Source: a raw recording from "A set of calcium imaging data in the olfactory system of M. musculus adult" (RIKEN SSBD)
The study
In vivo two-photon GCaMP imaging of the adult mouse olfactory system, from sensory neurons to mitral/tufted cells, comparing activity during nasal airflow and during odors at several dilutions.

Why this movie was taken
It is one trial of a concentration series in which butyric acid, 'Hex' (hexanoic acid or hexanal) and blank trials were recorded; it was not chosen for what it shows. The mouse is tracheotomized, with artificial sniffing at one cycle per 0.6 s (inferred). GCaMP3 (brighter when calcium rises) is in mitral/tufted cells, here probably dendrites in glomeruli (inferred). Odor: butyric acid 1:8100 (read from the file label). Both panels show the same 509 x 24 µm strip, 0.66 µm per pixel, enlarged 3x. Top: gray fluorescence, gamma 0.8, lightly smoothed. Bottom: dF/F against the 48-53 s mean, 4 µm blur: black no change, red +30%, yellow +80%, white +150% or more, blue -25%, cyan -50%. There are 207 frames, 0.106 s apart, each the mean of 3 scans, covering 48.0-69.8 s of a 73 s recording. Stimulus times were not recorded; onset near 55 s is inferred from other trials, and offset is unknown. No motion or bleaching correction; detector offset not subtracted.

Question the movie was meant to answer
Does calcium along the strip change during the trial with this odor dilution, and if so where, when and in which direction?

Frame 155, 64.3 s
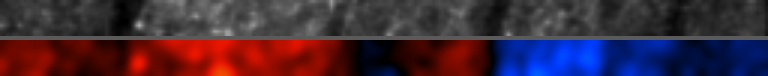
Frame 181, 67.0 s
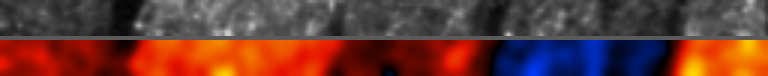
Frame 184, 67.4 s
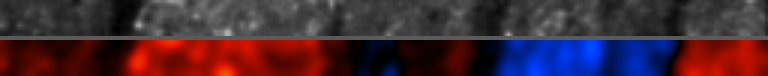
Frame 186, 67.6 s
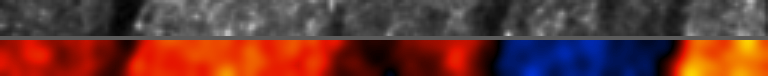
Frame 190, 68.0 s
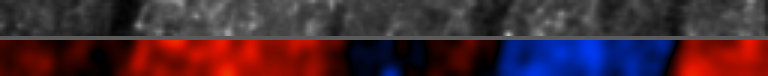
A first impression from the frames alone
A silenced glomerular channel is re-excited after the likely end of odor, growing sniff by sniff to a stable cycle. Seen: after about 6 s below baseline, these tufts pass baseline around 64.6 s and climb with each sniff until about 67 s. They then cycle between about 25% and 60% above baseline to the end, while the near end and the middle's far half fade. Note measurements: the blank trial lacks this, and the one 1:300 trial checked stays depressed. Inference: sensory neurons blocked by too much odor recover as the concentration falls and then respond to the lingering odor. In that case the late drive would be the low-dose response of the same receptor, and the glomerulus would report odor removal more strongly than odor presence. Lifting inhibition or a true off-response remains possible. The steady plateau is hard to explain by a single rebound.

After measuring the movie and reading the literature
Silenced smell channel revives after odor likely ends
In one of two trials with butyric acid, a patch of mouse olfactory bulb fired briefly, fell silent for about six to seven seconds, and then, soon after the odor probably ended, grew active again with each artificial sniff until it was almost twice its starting brightness.

Tests the claim needs but these files cannot give come first: a replicate, sensory-axon activity, odor at the nose, the true offset time, and intermediate doses. What follows is one region, one mouse, and a revival seen in 1 of 2 butyric trials.

In the butyric acid 1:8100 trial the far territory, probably a glomerulus, bursts at 55 s to +1.6, falls below baseline near 56.7 s and stays about 26% down. The ripple that airflow drives before odor shrinks to 8% of its size. From about 63 s the ripple returns, the cycle mean crosses baseline near 64.5 s, and it climbs sniff by sniff to about +0.94 by 68 s. After 67 s even the troughs lie above every pre-odor value. The near half of the middle strip rises again too. Drift is one pixel or less, no frames repeat, and neighbors move in opposite directions; averaging three scans cannot create a five-second rise. The excerpt ends at 69.8 s, so the fate of the plateau is unseen.

The blank is flat. Butyric 1:300 shows the same burst and silence but no revival. Both Hex trials excite the same tufts throughout odor, without silencing.

The cause is untested. The leading inference, at about 50%, is that overdriven sensory neurons stop spiking, recover after odor, and follow what lingers. The burst before silence, loss of the airflow cycle, and sniff-locked growth favor it. The late profile resembles Hex 1:8100 during odor (r=0.93, six regions), but leaving out the far region it resembles several other states as well, so this is suggestive only. Two measurements went against a simple version. At 1:300 two odor-driven neighbors fall below the level they had when the far region revived at 1:8100, yet it stays silent. And the bright patch, merely suppressed by Hex, also loses most of its sniff cycle, so that loss does not single out sensory-neuron block. Lasting inhibition in the bulb therefore remains a serious rival (about 25%), with rebound and residual Hex at about 10% each.

The record holds no paper text and searches did not find the paper; the file name suggests its Figure 6 may plot this trial. The nearest paper I opened, PMC4585128, traces declining mitral/tufted glomerular output after long odor to the sensory neurons, and cites Lecoq 2009, which I could not read. It reports weaker responses afterward, not revival. PMC11908152 explains nonmonotonic output by inhibition, and PMC3578271 describes transient OFF cells. What is left as new is the slow sniff-locked overshoot after silence, in a single trial: a new case of a known kind.

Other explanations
1. Bulbar inhibition (within or between glomeruli) outlasting the odor and then lifting, about 25%. For: suppression alone nearly abolishes the bright patch's sniff cycle in 2 of 2 Hex trials; nonmonotonic mitral/tufted output is attributed to inhibition (PMC11908152). Against: far stays silent at 1:300 after neighbors quiet, and at 1:8100 revives while B rises; release alone needs an added drive to reach +0.9.
2. True off-response or rebound, about 10%. For: timing near the likely offset. Against: cycle-by-cycle growth over about 5 s, then a sustained sniff-locked plateau; but the movie ends too early to see whether it decays.
3. A lingering different odor (for example residual Hex in the line), about 10%. For: late profile like Hex 1:8100. Against: absent before odor in this trial, and the far response in Hex trials clears by about 64 s. Not cleanly excluded: in Hex 1:100, B stays at +0.11 and the bright patch at -0.21 to the end.
4. Change of mouse state or artificial airflow, about 3%. For: B and far rise while the bright patch falls, and the sniff phase of some regions shifts during odor. Against: A and C decay smoothly meanwhile and the sniff rate is about unchanged (1.65-1.67 Hz).
5. Motion, focus, bleaching or display, about 2%: see observation details.

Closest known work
Nearest opened: PMC4585128 (passages). Same: mitral/tufted glomerular output declines after strong or long odor, traced to sensory neurons. Differs: reduced later responses for minutes, no re-excitation above baseline. What is left as new: only the slow, sniff-locked overshoot after silence, in one trial.
- PMC6666444 (Lecoq, Tiret & Charpak 2009, peripheral adaptation at high concentration): tried, not in the open collection; known through PMC4585128 and memory. Probably the closest for burst then decline; whether it shows post-odor activity is unread.
- PMC11908152 (passages opened): mitral/tufted glomeruli respond nonmonotonically to dose; explained by inhibition and said not to be rapid adaptation. Passages read do not report revival after odor.
- PMC3578271 (passages opened): transient OFF responses in juxtaglomerular neurons.
- PMC9925048 (passages opened): locust receptor neurons inhibited during odor, firing at once on removal.
- PMC7335155 (passages opened): antagonism in sensory neurons; not this time course.
- Leads from memory, not opened: Tadres et al. 2022 (fly larva, depolarization block with OFF response; a guessed id failed) and Patterson et al. 2013 (mouse odor afterimage), which could make this less new.

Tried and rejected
- Drift, saturation, repeated frames: measured and rejected.
- Bleaching: gives no rise and no opposite signs between neighbors.
- Spontaneous late activation: blank is flat by the same measurement, which does find Hex responses there.
- Different structures entering the plane: fine map matches onset and Hex maps.
- A and C as a gauge of remaining odor, to predict when far recovers: failed between 1:8100 and 1:300.
- Pattern match as proof of a low-dose response: withdrawn as proof; not specific once far is left out.
- 'Stable by 67 s': still rises slightly to about 68.2 s.
- 'Reports removal more strongly than presence': the onset peak (+1.61) exceeds the late peak (+1.33); true only of the mean, about 0.0 over 55-62 s against about +0.9 late.
- Dose dependence of recovery time: two doses only.

